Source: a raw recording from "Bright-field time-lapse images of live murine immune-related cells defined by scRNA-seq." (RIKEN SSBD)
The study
Single live mouse cells were filmed, then isolated by an automated cell picker and profiled by single-cell RNA sequencing, which gave each cell its type. One set covers three cell lines (T cell, leukemia, hematopoietic progenitor); the other covers primary blood CD4+ T, CD8+ T and B cells.

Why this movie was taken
It is one of many recordings in a collection pairing live-cell images with sequencing-based cell types, and was not chosen for any event. This cell was assigned to the T cell line; the three lines were apparently imaged as a mixture (inferred from the file name). Label-free greyscale bright field, one focal plane, 20x objective; brightness is optical contrast and depends on focus, not a reporter. 30 frames, 1 min apart, 0 to 29 min. The 32 x 32 µm crop was enlarged 4x (0.08 µm per pixel as shown; original 0.32), so fine detail is limited. Contrast is fixed; no frames were dropped or averaged. The crop appears re-centred on the cell each frame, so travel cannot be read. Any other cell in view is of unknown type. No treatment is recorded; medium, temperature and substrate are unknown.

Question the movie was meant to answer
None specific is stated; what do the outline, shape and internal contrast of this cell do, if anything, over 29 min?

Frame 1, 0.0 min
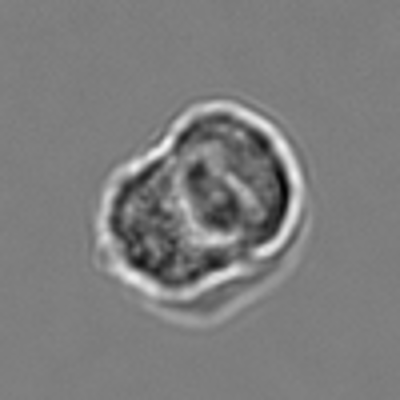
The system is a single living mouse cell, later assigned by its RNA to a T cell line. Such cells carry a large nucleus and cytoplasm packed with mitochondria and vesicles, enclosed by a plasma membrane over a thin actomyosin cortex. In other lymphocytes, actin polymerisation pushes out thin protrusions while myosin squeezes the cortex, so shape reports the balance between the two. With no treatment recorded, this movie can probe only spontaneous behaviour: whether the cell holds, remodels or loses its shape over 29 min.

The cell now looks intact and polarised, with a sharp, continuous edge and a body roughly 16-18 µm long. It is divided into two lobes by a shallow waist. One is round and smooth and probably holds much of the nucleus; the other is coarsely granular, as expected of organelle-rich cytoplasm. An oval outlined between them, about 5 by 7 µm, could be a nuclear lobe or fold, a large nucleolar region, or a vacuole; unlabelled contrast cannot decide. Along one flank, the cell extends a faint sheet 2-3 µm past the body, probably a thin actin-driven lamella, and a small bump sits on the granular lobe. The waist suggests uneven cortical tension, though two touching cells or a late division are not excluded by one frame.

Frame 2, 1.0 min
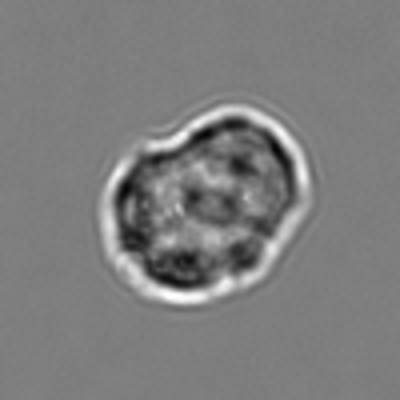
The cell remodels its cortex and reorganises its contents within a minute, so its shape is actively changing. It no longer shows the thin sheet along its flank. The thicker body now bulges into part of that space, filling the indentation on that side and placing dark, probably organelle-rich, material there. The lamella was therefore probably partly retracted and partly filled by cytoplasm as cortical tension shifted. In other lymphocytes, actin turns over in seconds to minutes, fast enough for this. The small bump on the granular side is flattened into the edge but still faintly visible at nearly the same place, and the cell keeps a notch on the opposite flank.

Inside, the smooth and granular halves are no longer distinct, and the central oval is smaller, about 3-4 µm across. Its contents may have shifted as the cell deformed, but rolling or a focus change could also alter this contrast. With one side of the waist filled and no partition visible, two touching cells or a late division now seem less likely than one deformable cell.

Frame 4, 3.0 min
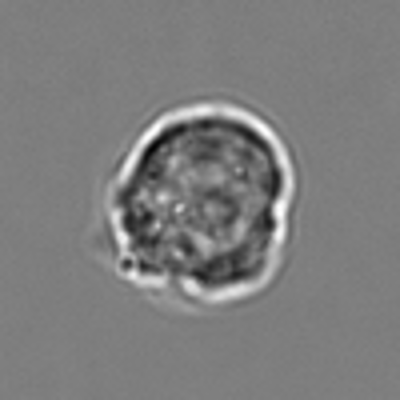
The cell switches its contraction and protrusion sites within two minutes: a transient constriction relaxes, and the cell then polarises into a smooth dome opposite a ragged, active side. At 2 min the flank notch sharpened and pinched off a rounded lobe 6-7 µm wide, but by 3 min the notch had gone and the lobe had merged into the dome. This reversal argues against cytokinesis and fits a local, temporary rise in cortical myosin tension, or cytoplasm pushed past a weaker cortex.

Opposite the dome, the cell now extends faint sheets 2-3 µm past its granular edge, probably new actin-driven lamellae. The bump carried there since the start stands out again at 2 min and is now a round bead about 1 µm wide. It has lasted 3 min near one site, whereas blebs typically grow within tens of seconds [PMC9337749], so a lasting ruffle, a vesicle or a particle held at the surface is likelier than one bleb.

The central oval persists at about 4 µm, within a rounded zone bordered by darker cytoplasm on one side. A nucleolus in a large nucleus is therefore more likely than a vacuole, and the nucleus probably lies more centrally than I first suggested.

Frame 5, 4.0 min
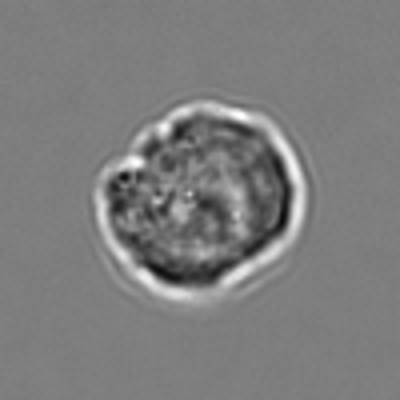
The cell withdraws or folds back its ragged margin and rounds up along most of its outline, while probably swinging its whole body about 50° in plane. Its outline, internal texture and edge bead all shift 40-57° the same way around the perimeter, so the active corner is probably the old ragged side carried round rather than a newly activated flank. The faint sheets and the gap in the granular edge give way to a smooth, continuous contour, and the side indentation flattens out. On the active flank, the cell carries a shallow scallop about 3 µm wide between two sharp notches, next to a broader granular lobe. Local contraction at the notches with cytoplasm bulging between them would produce this, as would small blebs or ruffles; nothing shows the membrane lifting clear of the cortex.

The bead no longer stands out from the edge, but a dark spot of the same size lies just inside it at the active corner, so it was probably carried there and drawn in rather than lost. Coarse organelles still gather behind the uneven side, so the front-like polarity seems to persist. The central oval is now an incomplete dark arc, which weakens its reading as a nucleolus.

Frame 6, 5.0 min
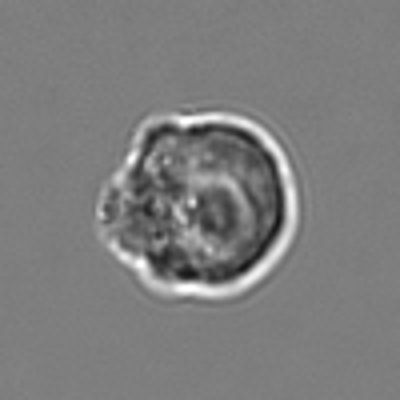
The cell contracts around its granular side and pushes out a blunt, snout-like protrusion, sharpening its polarity again. Opposite a smooth dome, the granular lobe has become a thin-looking extension about 7 µm wide at its base and 3-4 µm long, set between indented shoulders. Its edge gives much weaker contrast than the dome's, so the cell is probably thinner there. Dark granules reach almost to the tip. A newly formed bleb usually excludes organelles, so this is more likely a lamella or ruffle with cytoplasm moving in behind it, although an older bleb could also have filled. Myosin tension at the shoulders could help drive that flow.

The scallop from 4 min has flattened into a nearly straight flank, so that bulge was also short-lived, unless the cell turned.

The central oval is complete again, a darker core of 3-4 µm inside a pale 5-7 µm ring within the domed part. Its broken outline at 4 min was therefore probably due to tilt or focus, and a nucleolus or nuclear fold remains plausible.

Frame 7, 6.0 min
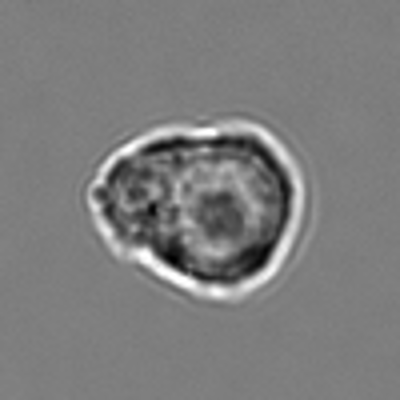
The cell draws in its shoulders and merges the snout into one broad, tapered lobe, becoming an egg shape with nucleus and organelles clearly separated. It lengthens from about 16 to 17 µm and narrows from about 15 to 14 µm, as a cortex squeezing its flanks would do. The snout's faint edge now has a strong, continuous outline, so that end has probably thickened as cytoplasm moved in; a focus shift could contribute. Only a bead about 1 µm wide remains at its tip.

Granules crowd the tapered end, while the broad end holds a pale, rounded zone of 7-8 µm around a darker, slightly lobed core near 4 µm. This favours a nucleus with a large nucleolus.

I have treated the granular end as front-like, but that is not established: in other migrating T cells, organelles gather behind the nucleus in a rear uropod. This end could equally be a rear, and with travel hidden by re-centring, direction cannot be decided.

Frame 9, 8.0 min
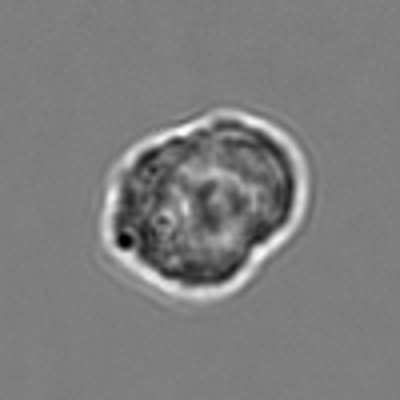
The cell gives up its egg shape within two minutes, turning about 30° in plane while it spreads its tapered end into a broad face and becomes a rounded, two-lobed body about 15-16 µm across. At 7 min it extended a faint sheet 1-2 µm past the flank on its granular side, with its edge broken by small notches; by 8 min most of the sheet is gone and the contour is continuous. This again fits brief actin-driven protrusion followed by retraction. The sheet tips the granular side back toward front-like, though not decisively.

A new notch beside the nuclear region deepens as the taper disappears, so contraction has probably moved there. Granules now spread in a wide crescent. At its edge sits a compact dark spot just over 1 µm wide. The tip bead, outline and internal texture all shift the same way by about 30°, which places the bead where this spot lies. The spot is therefore probably the same body drawn in or brought into sharper focus; its identity stays open.

The dark core now looks split around a paler centre. A single large nucleolus is therefore less secure: nuclear folds, several nucleoli or a focal shift would also fit.

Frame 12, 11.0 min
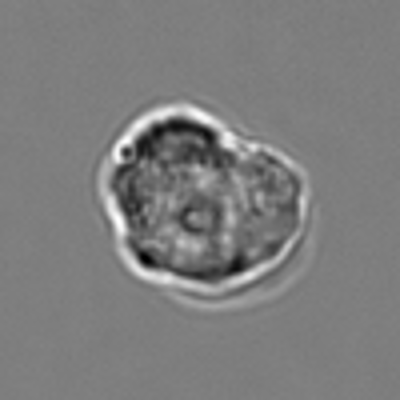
The cell turns about 60° in plane while repeating a cycle of pinching and bulging, now using the flank that was its smooth dome. The dark spot beneath the cortex shifts from its 8 min position by about 40° by 10 min and 60° by 11 min, and the organelle-rich side goes with it, reversing the previous turn. By 9 min, two opposed notches, one close to the notch seen at 8 min, bound a lobe about 8 µm wide. By 10 min they have relaxed and the lobe is absorbed into a broad, smooth dome. By 11 min the cell has a cleft and again carries a wide, weak-edged, relatively pale lobe beside a dark-capped one. The cleft lies about 40° round from one 9 min notch, in the direction of the turn, so the same weak site may have been carried round and tightened again. Shifting cortical tension that squeezes cytoplasm past a weaker region would explain the lobe; a broad bleb is also possible.

A faint margin 1-2 µm wide appears on successive parts of the perimeter, ending beside the new lobe. It advances the opposite way to the turn, so it is not simply carried; it may be a lamella protruding at changing sites, though a tilted edge could mimic it.

The granular side is therefore not the only active end, so my front-like reading weakens. The central core, now a pale-centred ring of about 3 µm, remains compatible with either a nucleolus or a vacuole.

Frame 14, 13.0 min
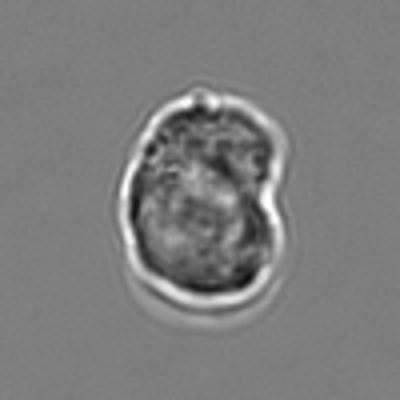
The cell lengthens and separates its organelles from its nucleus again, changing from a broad body of about 16 by 15 µm to a bean about 17 by 13 µm. At 12 min it gathers dark granules into a narrow lobe, while the pale nuclear region fills the broad side. By 13 min it bears a rounded notch between these regions. This may be the earlier cleft carried around as the cell turned, since the organelle lobe shifts the same way. A contractile cortex could maintain such a waist, but a new constriction would look similar.

The faint margin moves to a side flank, about 2 µm wide, then to the nuclear end by 13 min. If it is a lamella, it now lies opposite the organelles, so a uropod-like rear fits better than my earlier front-like reading.

The dark spot beneath the cortex sharpens at 12 min, then becomes hard to follow. The central ring blurs into a mottled core of about 4 µm, making a stable vacuole less likely, though focus may contribute.

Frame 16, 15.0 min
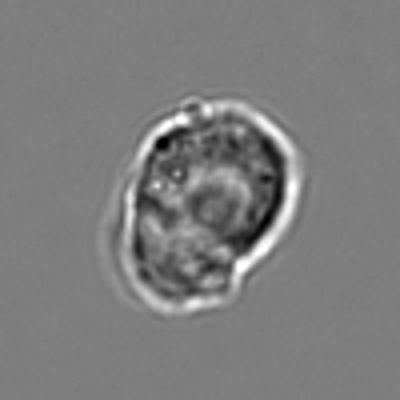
The cell stretches, then shortens again, as its constriction moves along one flank from the organelle-rich end toward the nuclear end. It reaches about 18 by 12.5 µm at 14 min, with the notch narrowed to a small cleft, and is back near 17 µm by 15 min. A bead just over 1 µm wide stays at the organelle-rich pole while the notch moves from about 10 to 13 µm away from it. Simple in-plane turning therefore cannot explain the shift; a travelling zone of cortical contraction could, as could one notch relaxing while another forms.

The notch now sets off a lobe 8-9 µm wide that contains granules, so the organelles are less segregated than at 13 min. The faint margin moves from that end onto its flank, probably by lamella remodelling, which again blurs any front-rear axis.

The central core sharpens into a ring of about 4 µm under a pale crescent, so its blur at 13 min was probably tilt or focus and is poor evidence against a vacuole. The dark spot beneath the cortex also returns, beside small refractile bodies that may be vesicles or lipid droplets.

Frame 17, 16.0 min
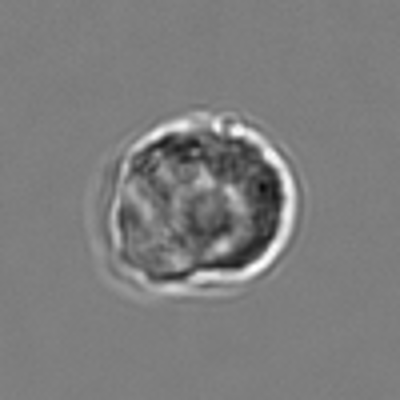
The cell shortens, rounds up and turns while its cleft opens. It goes from about 17 µm long to a compact body of roughly 14.5 by 13.5-14 µm, and its cleft flattens to a shallow step. Higher tension spread around the whole cortex would round it this way, as would loss of the local contraction holding the notch. Its outline covers less area, so at constant volume it has probably thickened.

The polar bead, the remnant of the notch and probably the dark spot and a small refractile body all shift 25-30° the same way around the cell. In-plane turning therefore explains most of this rearrangement, unlike the notch's move from 14 to 15 min.

The faint margin does not turn with them. It stays about 2 µm wide but now wraps the lobe opposite the bead and reaches past the old cleft, so the cell has probably protruded new lamella there, though an optical halo could mimic this. The central ring persists, blurrier, and its identity stays open.

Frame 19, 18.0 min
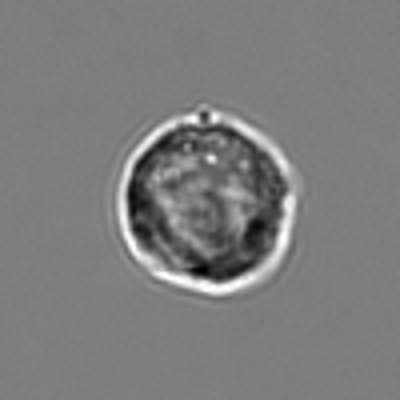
The cell gives up its polarity and becomes nearly circular in outline, probably because it withdraws its lamella while cortical tension evens out. At 17 min it is still angular and slightly broader, about 15 µm. It carries a sheet up to 2 µm wide opposite the bead, beside a weak-edged lobe set off by a dark internal line. By 18 min the sheet and lobe are gone and the body is about 14 µm across, with a strong edge almost all round; one focal plane cannot show whether it is a true sphere. A thin outer fringe remains around the cell, so the lost margin was probably real lamella rather than halo. Weaker attachment could also cause rounding; nothing shows mitosis, and the cell has rounded and repolarised before.

Dark organelles now form a peripheral rim around a pale, probably nuclear centre whose core remains indistinct. The bead persists after shifting about 20°, but the likely dark spot moves the opposite way, so rigid in-plane turning does not suffice. A small notch with a faint tab on one flank shows that the cortex is not wholly even.

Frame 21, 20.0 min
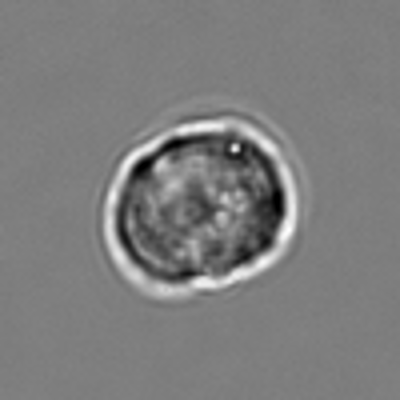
The cell breaks its round symmetry within a minute, so the rounding at 18 min was a brief pause, which makes mitotic rounding less likely still. By 19 min it pushes out a faint sheet 1-2 µm wide roughly opposite the former bead and forms an angular shoulder near the old tab. By 20 min the shoulder has smoothed, and a thicker, smooth lobe occupies the sheet's side next to a small notch. The cell is now an oval of about 16 by 14 µm. This fits an actin-driven lamella that cytoplasm then filled, with local contraction holding the notch, although a bleb could also make such a lobe. Across the cell from this lobe, a very faint margin now reaches nearly 2 µm past the edge, about twice the usual optical fringe, so a second thin protrusion may have started there.

The bead disappears by 19 min, probably reabsorbed or turned out of view. It did not simply become the refractile granule now under the cortex, since both were present at 18 min.

Dark organelles gather on the shoulder side at 19 min, then thin to a rim, exposing small pale bodies, perhaps vesicles, beside the indistinct core. Tilt or focus may contribute.

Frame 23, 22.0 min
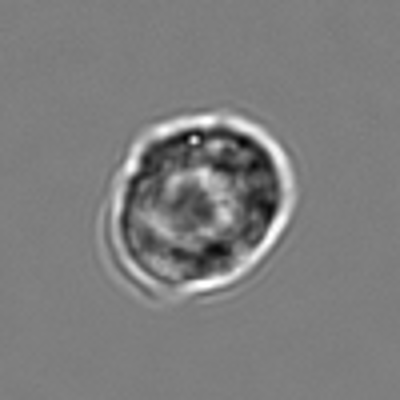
The cell rounds up again while turning, then pushes out a new thin margin, so it keeps replacing protrusions without settling on an axis. At 21 min it becomes angular, with its notch stretched into a nearly straight flank; by 22 min its body is smoother and about 14.5-15 µm across. The refractile granule shifts about 20° per minute around the cell, and the notch and flank shift the same way, so in-plane turning probably carries them. The granule staying beneath the edge suggests a cortical vesicle or lipid droplet.

By 22 min the cell shows a second, faint contour 1-1.5 µm outside the body, limited mainly to the flank beside the former lobe. This fits a new lamella better than a uniform halo, although a tilted edge could contribute.

Inside, a pale zone 6-7 µm wide reappears around a mottled core near 4 µm, with dark organelles on most sides. The nuclear region is therefore probably more central now, but focus could also have restored it, and the core remains unidentified.

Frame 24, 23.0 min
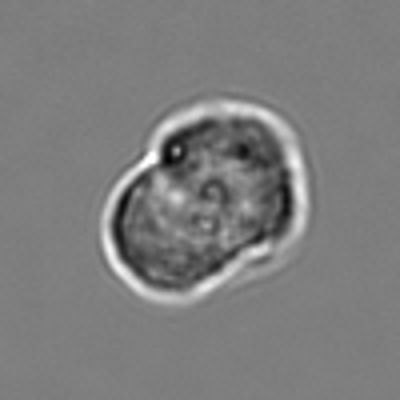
The cell breaks its roundness by tightening a waist, becoming a two-lobed body about 16-17 µm long. Two opposed notches, about 11-12 µm apart, fit a band of raised cortical myosin tension that squeezes cytoplasm to both sides. No partition crosses the waist, and similar paired notches relaxed at 9-10 min, so division remains unlikely.

The thin margin seen at 22 min is replaced by a thick, strongly outlined lobe reaching nearly as far, probably because cytoplasm filled the lamella. A faint margin 1-1.5 µm wide now bridges the opposite notch, perhaps membrane left thin as the cortex drew in.

The refractile granule shifts another 20-25° the same way, but neither the notch beside it nor the outline follows. It therefore probably moved with local cytoplasm or cortex as the waist formed, rather than with a turn of the whole cell.

The pale zone and mottled core give way to two small curled outlines about 2 µm across. Several nucleoli, nuclear folds or vesicles could produce them; the weaker contrast of the organelles suggests a different optical section, so a single large nucleolus loses support.

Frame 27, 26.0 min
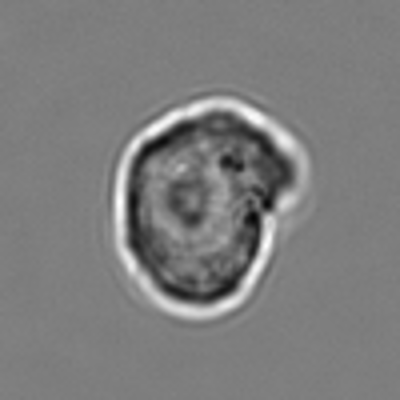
The cell concentrates its uneven waist into one deep cleft and leaves a small, hook-like lobe beside it. At 24 min both notches persist, but by 26 min one has flattened while the other is sharp, consistent with cortical tension focusing on one flank. At 25 min a line runs about 5 µm inward from the cleft, the nearest thing yet to a partition. It shortens by 26 min, and the nuclear zone stays whole on one side, so a membrane fold or overlapping lobe is likelier than cytokinesis.

The refractile granule swings back about 25° by 24 min and lies deeper, just over 3 µm from the edge, while the outline does not turn. It therefore moves partly on its own and is not fixed to the cortex.

A faint sheet 1-2 µm wide appears along the larger lobe at 24 min, reaches the cleft at 25 min and is largely lost by 26 min, probably another short-lived lamella. From 25 to 26 min the cleft shifts roughly 40°, but nearby dark granules and the general outline only 10-20°, so turning alone cannot carry it.

The core returns as a 3-4 µm ring within a 7-8 µm pale zone. Its curled outlines at 23 min were therefore probably a different optical section, weakening my case against one large nucleolus.

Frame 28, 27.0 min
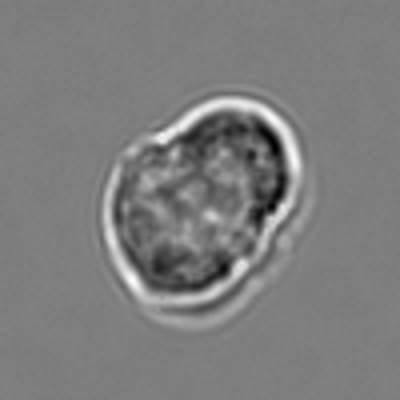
The cell relaxes its deep cleft and spreads a new thin margin along the same flank, so contraction gives way to protrusion there within a minute. The hook-like lobe merges into a broad, rounded end, leaving only a shallow indentation. Dark granules stay beside it, in nearly the same place, so local loss of myosin tension explains the opening better than turning. The line running inward is also gone, which further weakens any reading as cytokinesis.

A faint sheet 1.5-2 µm wide now bridges the indentation and continues around one pole, probably as an actin-driven lamella. It could partly be membrane left behind as the thicker body drew in; re-centring hides which edge moved. On the opposite flank, the cell forms a small, weak-edged step, making a lopsided waist again.

The nuclear core and pale zone dissolve into mottling, with dark material gathered in both end lobes. Deformation may have moved the contents, but such a sudden change also fits tilt or focus, so it says little about the nucleolus.

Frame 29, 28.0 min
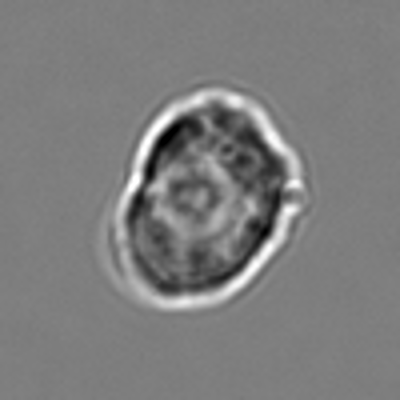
The cell withdraws its broad lamella and starts a new one on another flank, keeping a mild waist. The sheet that bridged the indentation is gone, leaving a smooth, strong edge with a bead 1-1.5 µm across, possibly a collapsed remnant or a small bleb. A faint margin 1-2 µm wide now lies along the flank roughly opposite, fitting actin assembly that switches sites. The former step and indentation have possible counterparts 30-50° around the perimeter, both displaced the same way. Two dark-centred bodies beside the nuclear zone, however, keep almost the same bearing as the granules seen near the cleft at 26-27 min. A turn that large is therefore unlikely if these are the same bodies, and the constrictions more probably shifted along the cortex or formed anew. The margin appears on the other side of the earlier sheet, which turning alone could not explain either.

Inside, the core returns as a dark ring of about 4 µm with a pale centre, within a pale zone of about 7 µm rimmed by dark cytoplasm. Its loss at 27 min was therefore probably tilt or focus. The ring still fits a nucleolus or nuclear fold, but does not identify it. The two dark-centred bodies may be vesicles or lipid droplets, now in sharper focus.

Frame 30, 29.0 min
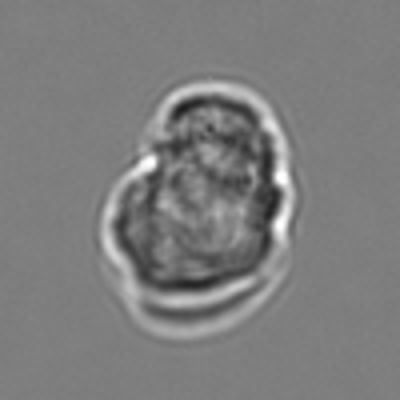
The cell sharpens its waist on one flank and pushes out a smooth, organelle-free crescent about 3 µm deep and 12 µm wide at one pole, its largest clear protrusion yet; its projected area grows by nearly a fifth within a minute. A distinct contour remains beneath the crescent, enclosing a body about as long as the whole cell at 28 min. This could be membrane lifted off an older cortex, as in a pressure-driven bleb, which in other cells leaves such an actin scar [PMC5532237], and the sharpened cleft fits stronger contraction raising that pressure. A broad lamella could look similar, and the crescent is far wider than the roughly 3 µm blebs of T cells with reduced Arp3 [PMC7028084]; one frame cannot separate them. Some earlier margins I called lamellae may also have been blebs.

On the adjoining flank, the body bulges into the former margin, probably because cytoplasm filled it. The opposite bead is gone, and the core is again mottled, perhaps through tilt or focus.

Over 29 min, the cell stays intact and undivided, repeatedly switching contraction sites and turning back and forth. Its thin margins nevertheless appear mostly along the same half of its perimeter relative to the surroundings, so a weak persistent front is possible, although oblique optics could favour that side. The nucleus is probably central, but its core remains unidentified.

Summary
A lymphocyte's shape reflects a balance. Its contractile actomyosin cortex squeezes the cell, while actin assembly or internal pressure pushes the membrane out, and cytoplasm flows toward weaker regions. This T-line cell shifts its shape throughout without settling, and probably turns back and forth in plane. It starts two-lobed with a thin margin (0 min), fills that space by 1 min, and pinches off a lobe that merges back (2-3 min). It swings about 50° (3-4 min), forms an organelle-rich snout (5 min), becomes egg-shaped (6 min), then broadens. Opposed notches form and relax (9-10 min) while it turns about 60° (8-11 min). It elongates to about 18 µm while its cleft moves along one flank (13-15 min), then rounds to about 14 µm by 18 min. By 19 min it protrudes again, probably turning at 20-22 min. A waist (23 min) sharpens into one cleft (26 min) that opens by 27 min. At 29 min a smooth crescent lies beyond a distinct inner contour. The cell stays intact and undivided. Myosin and actin roles are inferred from other lymphocytes, not measured.

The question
The movie answers the question clearly for outline and shape, but only partly for internal contrast. The outline changes within 1-2 min: notches and faint margins appear, disappear and change flank (0-3, 9-11, 23-29 min), with rounding at 18 min followed by renewed asymmetry. Most margins still fall on the same half of the perimeter relative to the surroundings, even while the contents turn; this could be a weak persistent front or an optical bias. Organelles sometimes segregate from the pale, probably nuclear region (6, 12-13 min) and sometimes form a rim around it (18 min). The core alternates between a ring of about 4 µm (15, 28 min), curled outlines (23 min) and mottling (27, 29 min). Tilt, turning and focus could cause much of this. Migration cannot be judged because the crop is re-centred, and forces were not measured.

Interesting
1. The 29 min crescent resembles membrane lifted off an older cortex, and the 0 min margin has a similar double contour. The cell may therefore mix blebs with lamellae, although the crescent is much wider than the roughly 3 µm blebs of Arp3-depleted T cells [PMC7028084]. Confidence is low to moderate. Imaging membrane and F-actin at 1-2 s intervals would separate them: a new bleb initially lacks cortical actin, whereas a lamella carries it. Myosin and Arp2/3 inhibitors would test the drivers.

2. The cleft's shift at 14-15 min, while the polar bead stayed put, could be a travelling contraction, or one notch relaxing as another forms. Confidence is moderate that in-plane turning alone is insufficient, but low for a wave. Fast imaging of labelled myosin with surface landmarks would test this.

3. The refractile granule lies beneath the cortex while shifting about 20° per minute (20-23 min), then swings back about 25° and deeper by 24 min. The cell's outline and texture turn with it only until 22 min, so whole-cell turning explains the start but not the later movement; cytoplasmic flow or active transport could. Confidence is moderate for displacement, low for identity and mechanism. Lipid-droplet and lysosome dyes, nuclear and membrane markers, and 3D tracking could distinguish these, and would also identify the core.

